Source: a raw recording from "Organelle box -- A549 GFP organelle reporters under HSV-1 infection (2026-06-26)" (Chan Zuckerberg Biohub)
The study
Live A549 human lung adenocarcinoma cells, each well carrying one GFP-tagged organelle marker, are left uninfected or infected with mCherry-tagged herpes simplex virus 1 (HSV-1) at MOI 3 and imaged on a spinning-disk confocal.

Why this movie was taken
It is one of 32 infected fields (wells B5, C5) filmed with this marker, alongside 9 uninfected fields (well A5). It was not chosen for what it shows and may be uneventful. Four panels show one field: top left, GFP-tagged G3BP1, a marker for stress granules (maximum projection, which may not span the cells' whole depth); top right, label-free phase, one plane; bottom left, the virus's mCherry, which reports infected cells, one plane; bottom right, Hoechst (DNA), one plane. Seven frames at 0, 3, 6, 9, 12, 15 and 18 h after virus was added; 0.352 µm per pixel. Cells can move, divide or detach unseen between frames. Fluorescence is reduced in size, with gamma 0.7 and fixed contrast; the brightest parts can saturate. Bleaching, drift and focus are not corrected.

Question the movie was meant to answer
Do the G3BP1 signal, viral mCherry, cell shape and DNA staining change over 18 h after virus is added, and if so when and in which cells?

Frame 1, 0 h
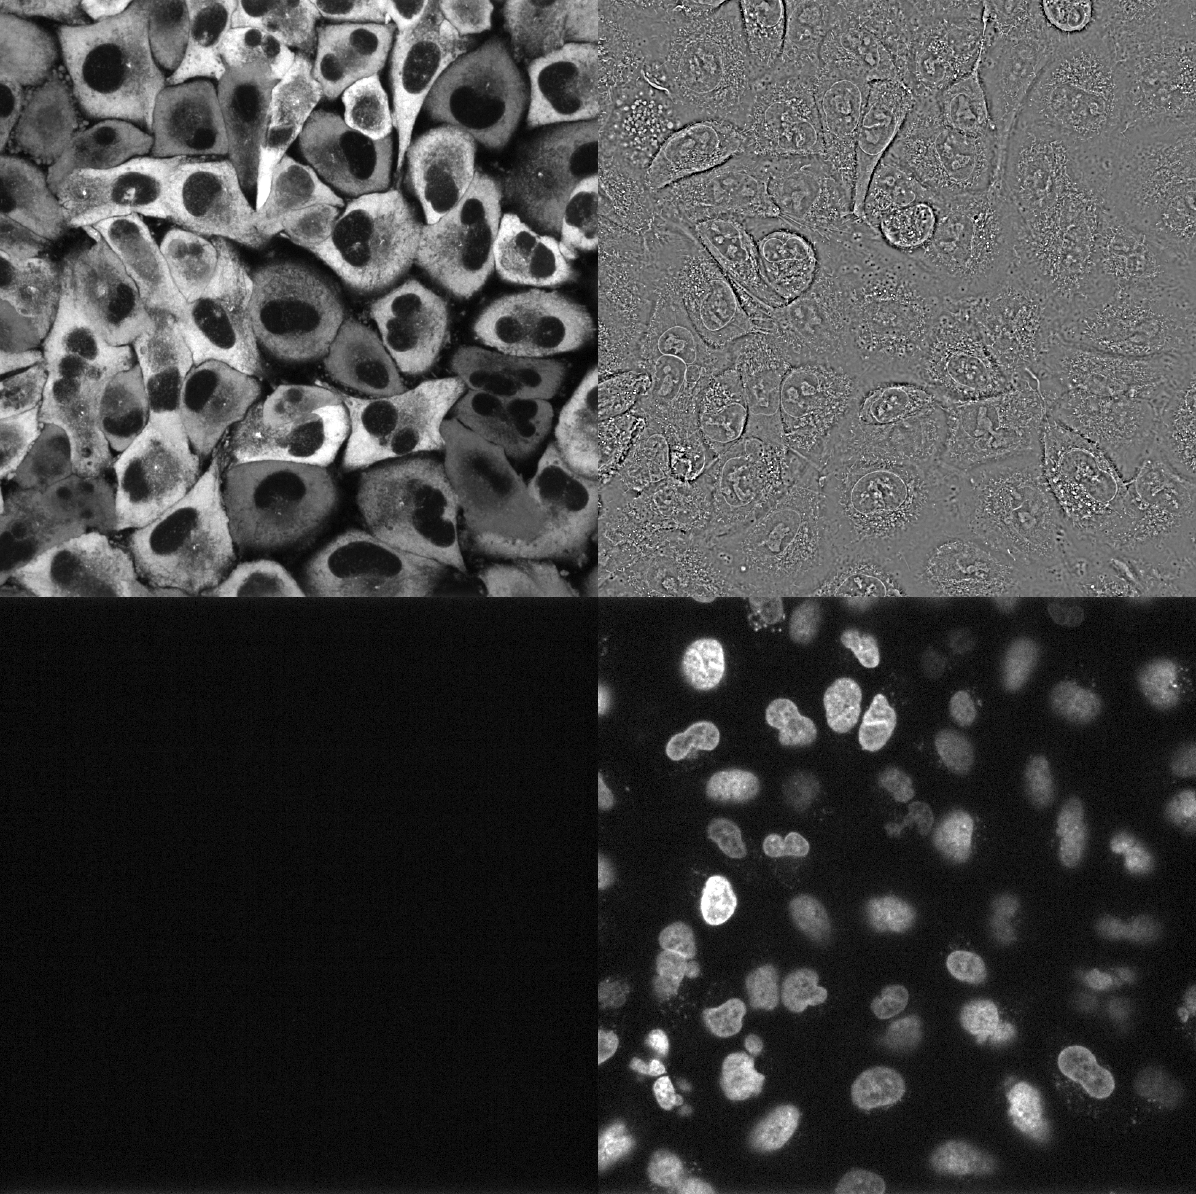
G3BP1 is in its resting state: these A549 lung epithelial cells hold it dissolved through the cytoplasm and out of the nucleus, so nuclei stand out as dark ovals in an even GFP haze. G3BP1 binds RNA. In other work, when translation initiation stalls, for instance after PKR senses double-stranded RNA and phosphorylates eIF2α, mRNAs released from ribosomes drive it to condense into stress granules. HSV-1 generates such RNA but also carries countermeasures: ICP34.5 restores eIF2α, Us11 blocks PKR, and the vhs nuclease degrades mRNA. The experiment asks which side prevails in each cell, and when.

Virus has only just been added, and no cell shows mCherry, as expected before viral genes are expressed. A few cells carry isolated small G3BP1 specks, too sparse to indicate a stress-granule response. Expression of the marker differs widely between neighbours, so later changes are best judged within each cell.

The monolayer is nearly confluent and mostly spread, with a few rounded cells that may be dividing or loosely attached. Many nuclei are bilobed or lobulated, and one cluster of small, bright DNA bodies suggests a fragmented, perhaps dying, nucleus. These irregularities precede any viral effect and must not be credited to infection later.

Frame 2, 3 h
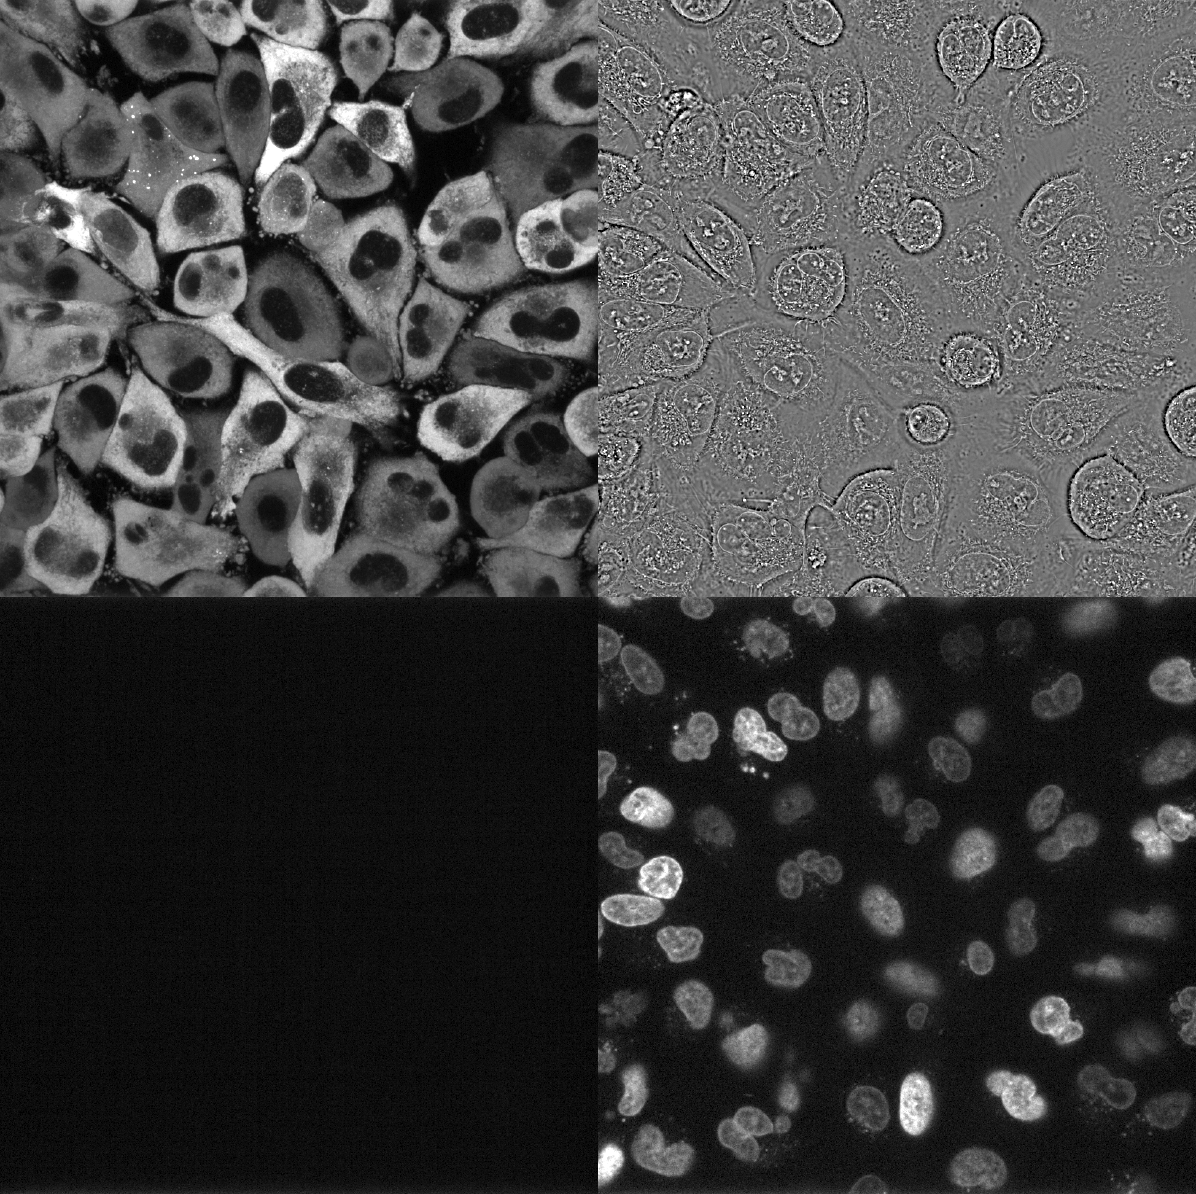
One cell now carries what look like stress granules, while nearly all its neighbours keep G3BP1 dissolved in the cytoplasm. In this spread, weakly expressing cell, a dozen or more compact G3BP1 foci stand out from a dim haze, so high marker levels are unlikely to have driven the condensation. A second cell near the bottom has a few small foci toward one edge. Stalled translation initiation would produce this. No cell has detectable mCherry, but virus may already be inside, since reporter protein takes hours to accumulate. No such foci-filled cell is seen in the uninfected fields at this time.

The monolayer is also beginning to loosen. Cells have shifted and changed shape, more have rounded, and dark gaps lined with small G3BP1-containing fragments separate some of them, probably membrane left by retracting edges. The loss of cover is still slight, from about 91% to 88% of the field. Uninfected cells, which started sparser, hold or extend their cover over the same hours, so early virus-induced retraction is more likely than ordinary motility. Nuclei show no consistent change in DNA staining.

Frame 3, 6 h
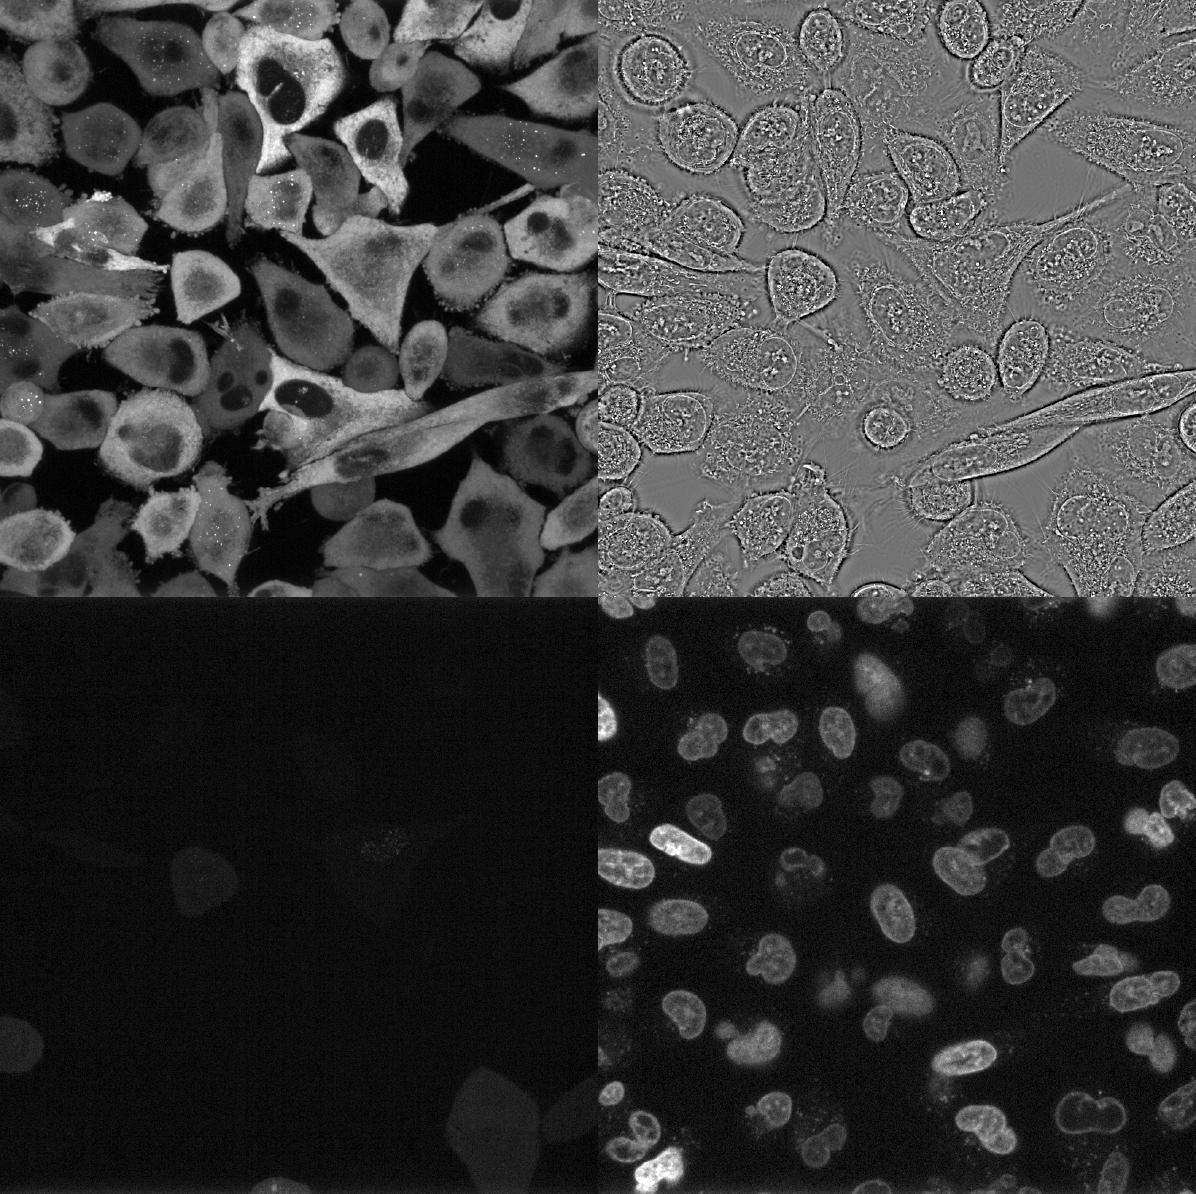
Viral gene expression has begun: about ten cells now carry mCherry, roughly half of them only just above background. Several of these have also reorganised their nuclei. In at least three, DNA staining is reduced to a thin rim around a dim interior, as expected when viral replication compartments push host chromatin aside. One triangular cell has mCherry puncta over such a nucleus, possibly assembling viral structures if the reporter is fused to a virion protein.

Small G3BP1 foci now appear in more cells, but mainly in ones without detectable mCherry; the clearly mCherry-positive cells keep G3BP1 diffuse. Viral countermeasures could be preventing condensation there: in other work vhs arrives with the virion, ICP34.5 acts after viral DNA synthesis begins and Us11 acts late (PMC4810271). Uninfected fields lack such foci-filled cells, so the foci probably follow exposure to virus. Their bearers could be early in infection, abortively infected or responding to infected neighbours.

Diffuse G3BP1 has also dimmed, by about a fifth since 0 h in the typical cell area, before most cells show mCherry. Retraction has progressed to about 81% cover, including around mCherry-negative cells. Nuclei look less dark in G3BP1, but rounding places cytoplasm over them in projection, so this need not mean nuclear entry.

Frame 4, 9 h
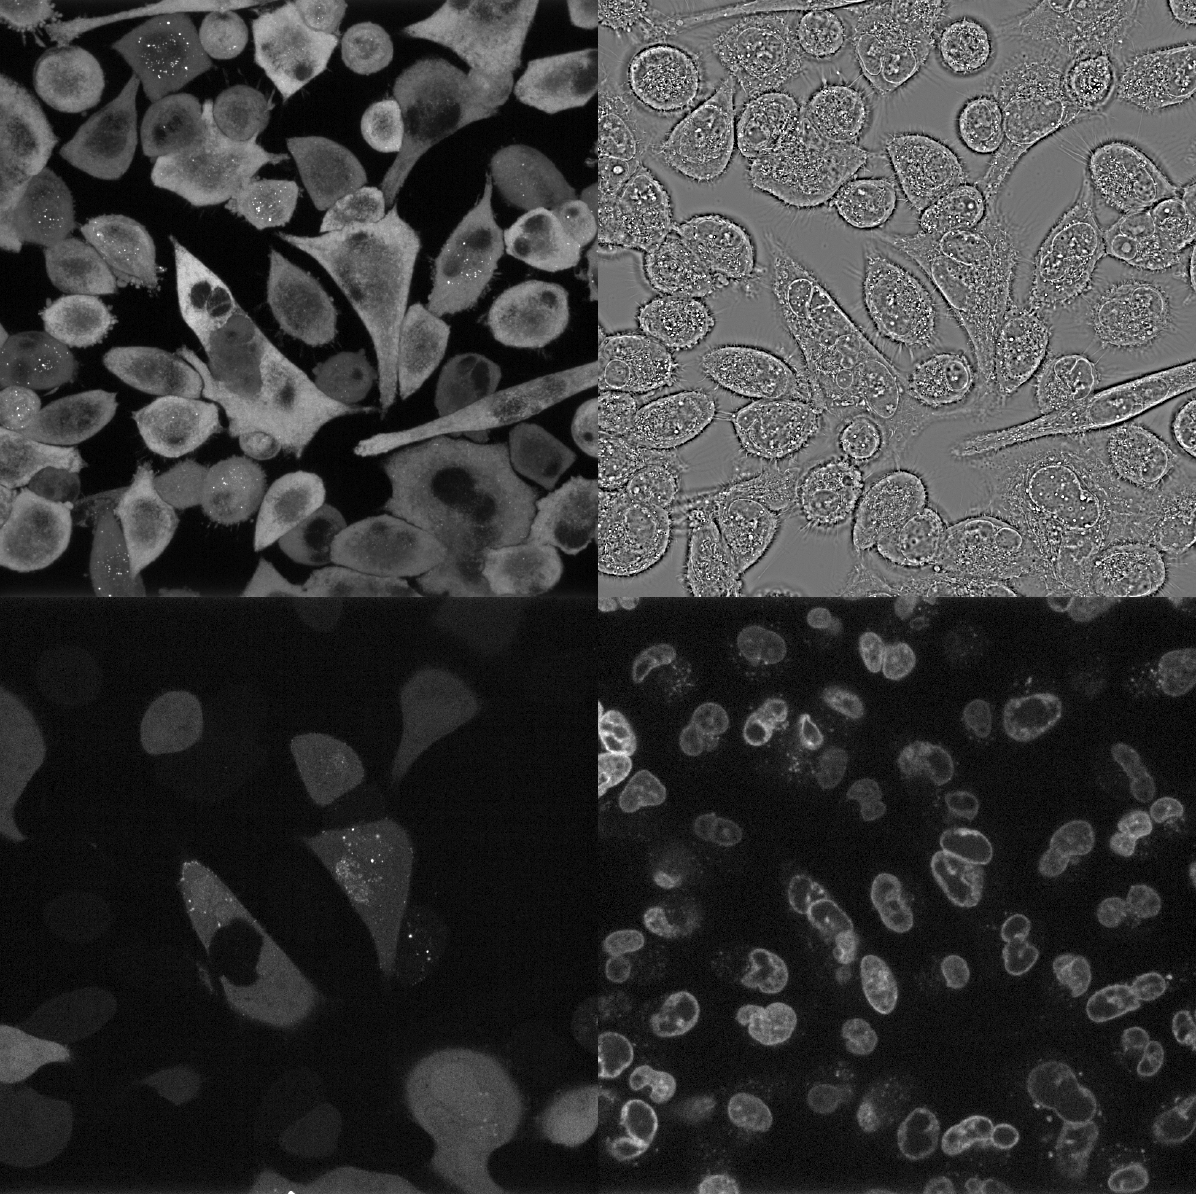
Viral gene expression has spread and strengthened: roughly a dozen cells now make obvious mCherry and about as many again are faintly positive, as expected when infections start and progress at different rates. Rim-like DNA staining around dim interiors has risen from about a tenth to a third of nuclei, including most clearly positive cells, supporting expansion of viral replication compartments against host chromatin. A spread cell near the bottom already has a strongly rimmed nucleus but no detectable mCherry, so absence of reporter does not prove absence of infection. The triangular cell has brightened and gained cytoplasmic mCherry puncta, and a neighbour carries a few; these could be assembling or internalised virions, or reporter aggregates.

G3BP1 foci still separate from strong mCherry. Compact foci mark at least six cells, all without obvious reporter, and the clearest of these still have DNA-filled nuclei; positive cells keep G3BP1 diffuse. This suits condensation before, or without, productive infection, and viral suppression once it is under way.

Many cells have rounded or narrowed and cover has dropped from about 81% to 71%, the largest loss so far. Yet a mCherry-positive cell near the bottom, probably the one seen at 6 h, has spread flatter, so rounding does not simply follow reporter expression. One elongated positive cell surrounds or overlaps a mCherry-poor body, possibly another cell.

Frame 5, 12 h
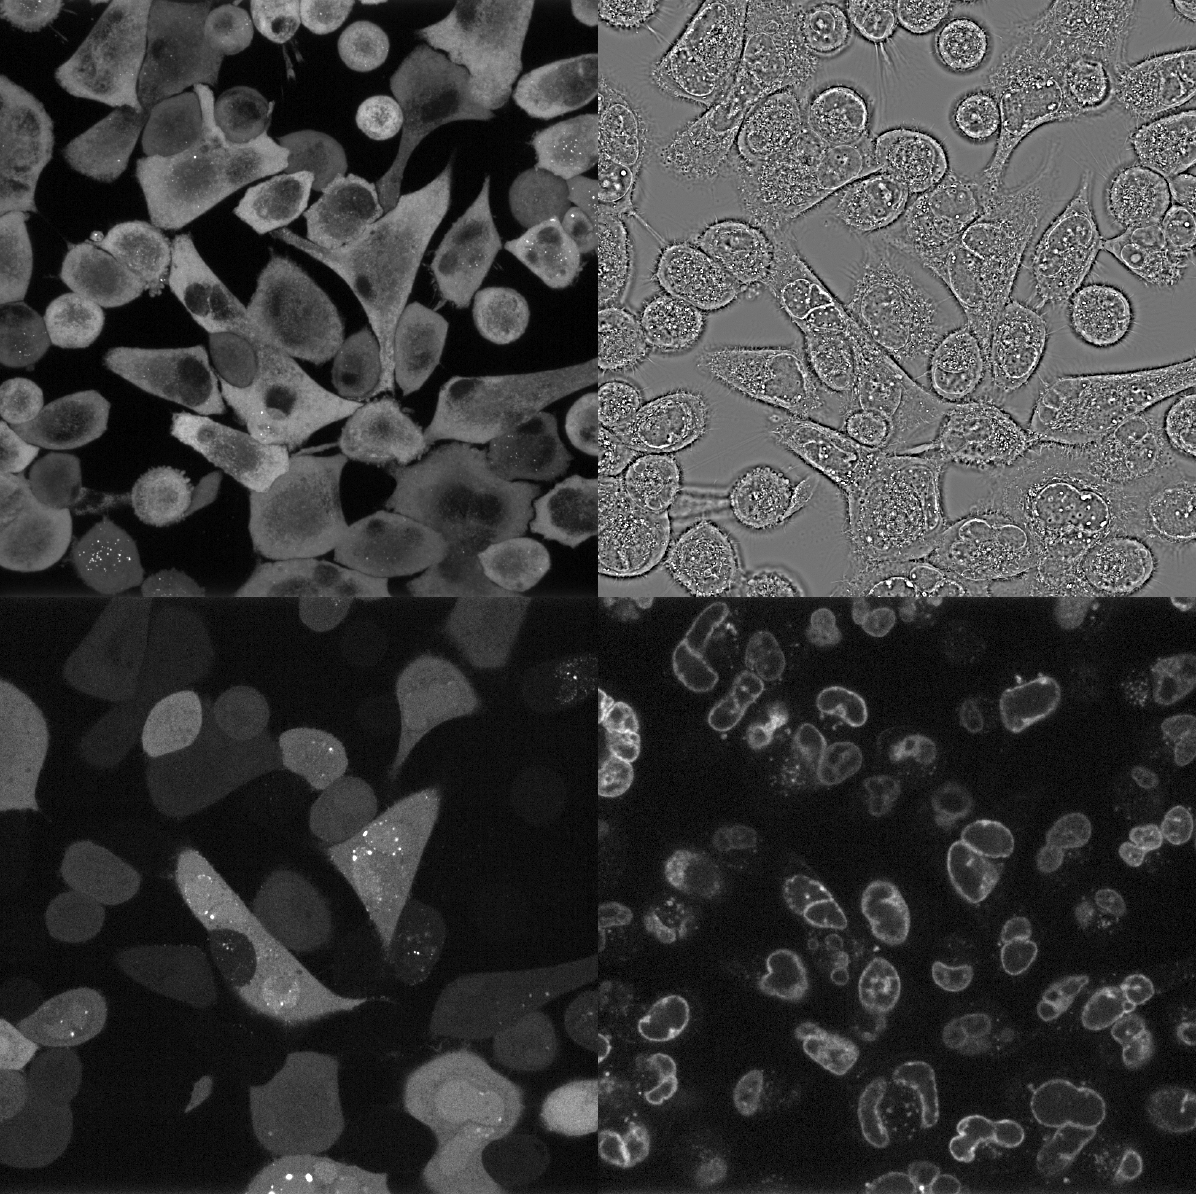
Infection now involves much of the field: detectable mCherry has spread from a little under half of the cell area at 9 h to more than four fifths, still faint in many cells, while earlier positives have brightened. The triangular cell's mCherry puncta have become larger and brighter, consistent with virion proteins or reporter aggregates accumulating. Rimmed DNA with a dim interior marks more nuclei, as expected when replication compartments expand. The cell near the bottom with a rimmed nucleus remains almost without mCherry, so reporter output lags behind nuclear change in some cells.

G3BP1 foci have become rarer rather than spreading with infection. Two clear foci-bearing cells lack obvious mCherry. At the top, a weakly G3BP1-expressing cell, probably the one full of foci at 9 h, is now mostly diffuse and faintly mCherry-positive, which fits viral countermeasures dissolving granules as gene expression begins. But at least one other cell lost most of its foci without clear reporter, so recovery from stress remains possible.

Net retraction has paused, with cover steady at about 71%. Several cells, including mCherry-positive ones, have re-spread, so the earlier rounding was reversible in individual cells. Their nuclei again exclude G3BP1 clearly, supporting geometry over nuclear entry. The mCherry-poor body has shifted and become a compact oval, favouring a separate cell.

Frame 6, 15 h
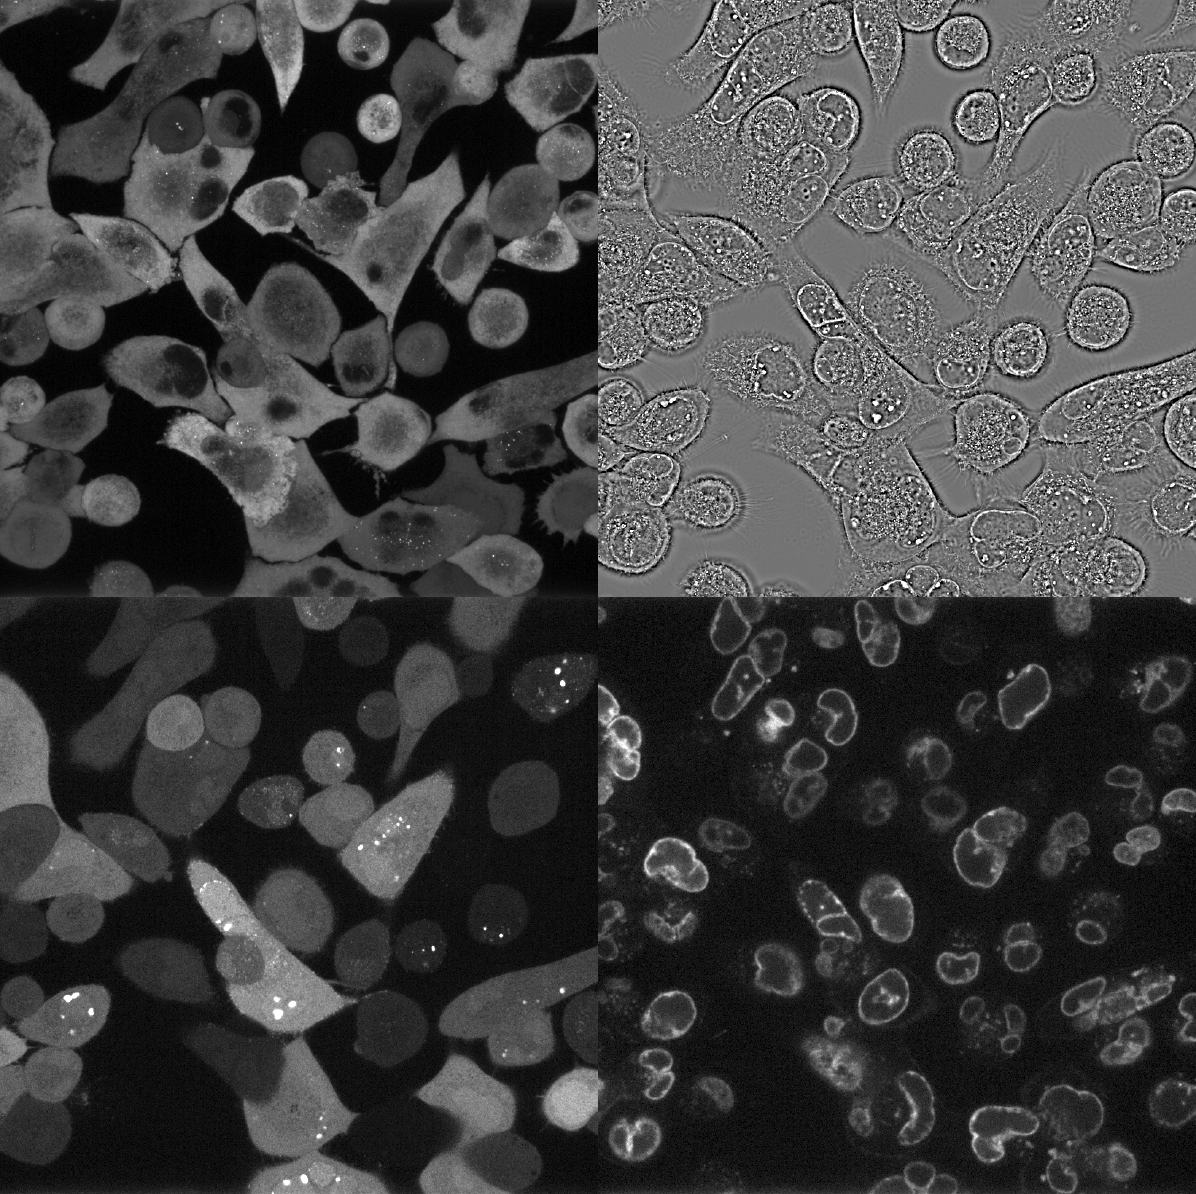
Infection has become nearly field-wide: almost all cells now make some mCherry, as late starters catch up with the early ones. In the spindle-shaped cell and a positive cell at the left edge, mCherry puncta have grown into larger bodies, and several other cells have newly visible puncta. This fits accumulating viral products or reporter aggregates. The oval body against the spindle cell, mCherry-poor at 12 h, now has clear signal and looks like a separate cell infected later. Rimmed DNA with a dim interior now marks more than half of the nuclei.

A cell near the bottom, with largely diffuse G3BP1 at 12 h, has formed dozens of small foci. It remains nearly mCherry-negative, yet its nucleus has been strongly rimmed since 9 h, so it is very probably infected, and condensation can begin hours after the nucleus is remodelled. Weak output of viral protein could leave it with fewer countermeasures, or stalled translation could be limiting the reporter itself. At least two mCherry-positive cells also contain small foci, so the separation noted at 9 h is not absolute: viral suppression may be incomplete, or these specks may not be true stress granules. Most positive cells remain diffuse.

One mCherry-poor cell has spread and ruffled its margin, while the large flat positive cell has contracted, so shape still does not track reporter level.

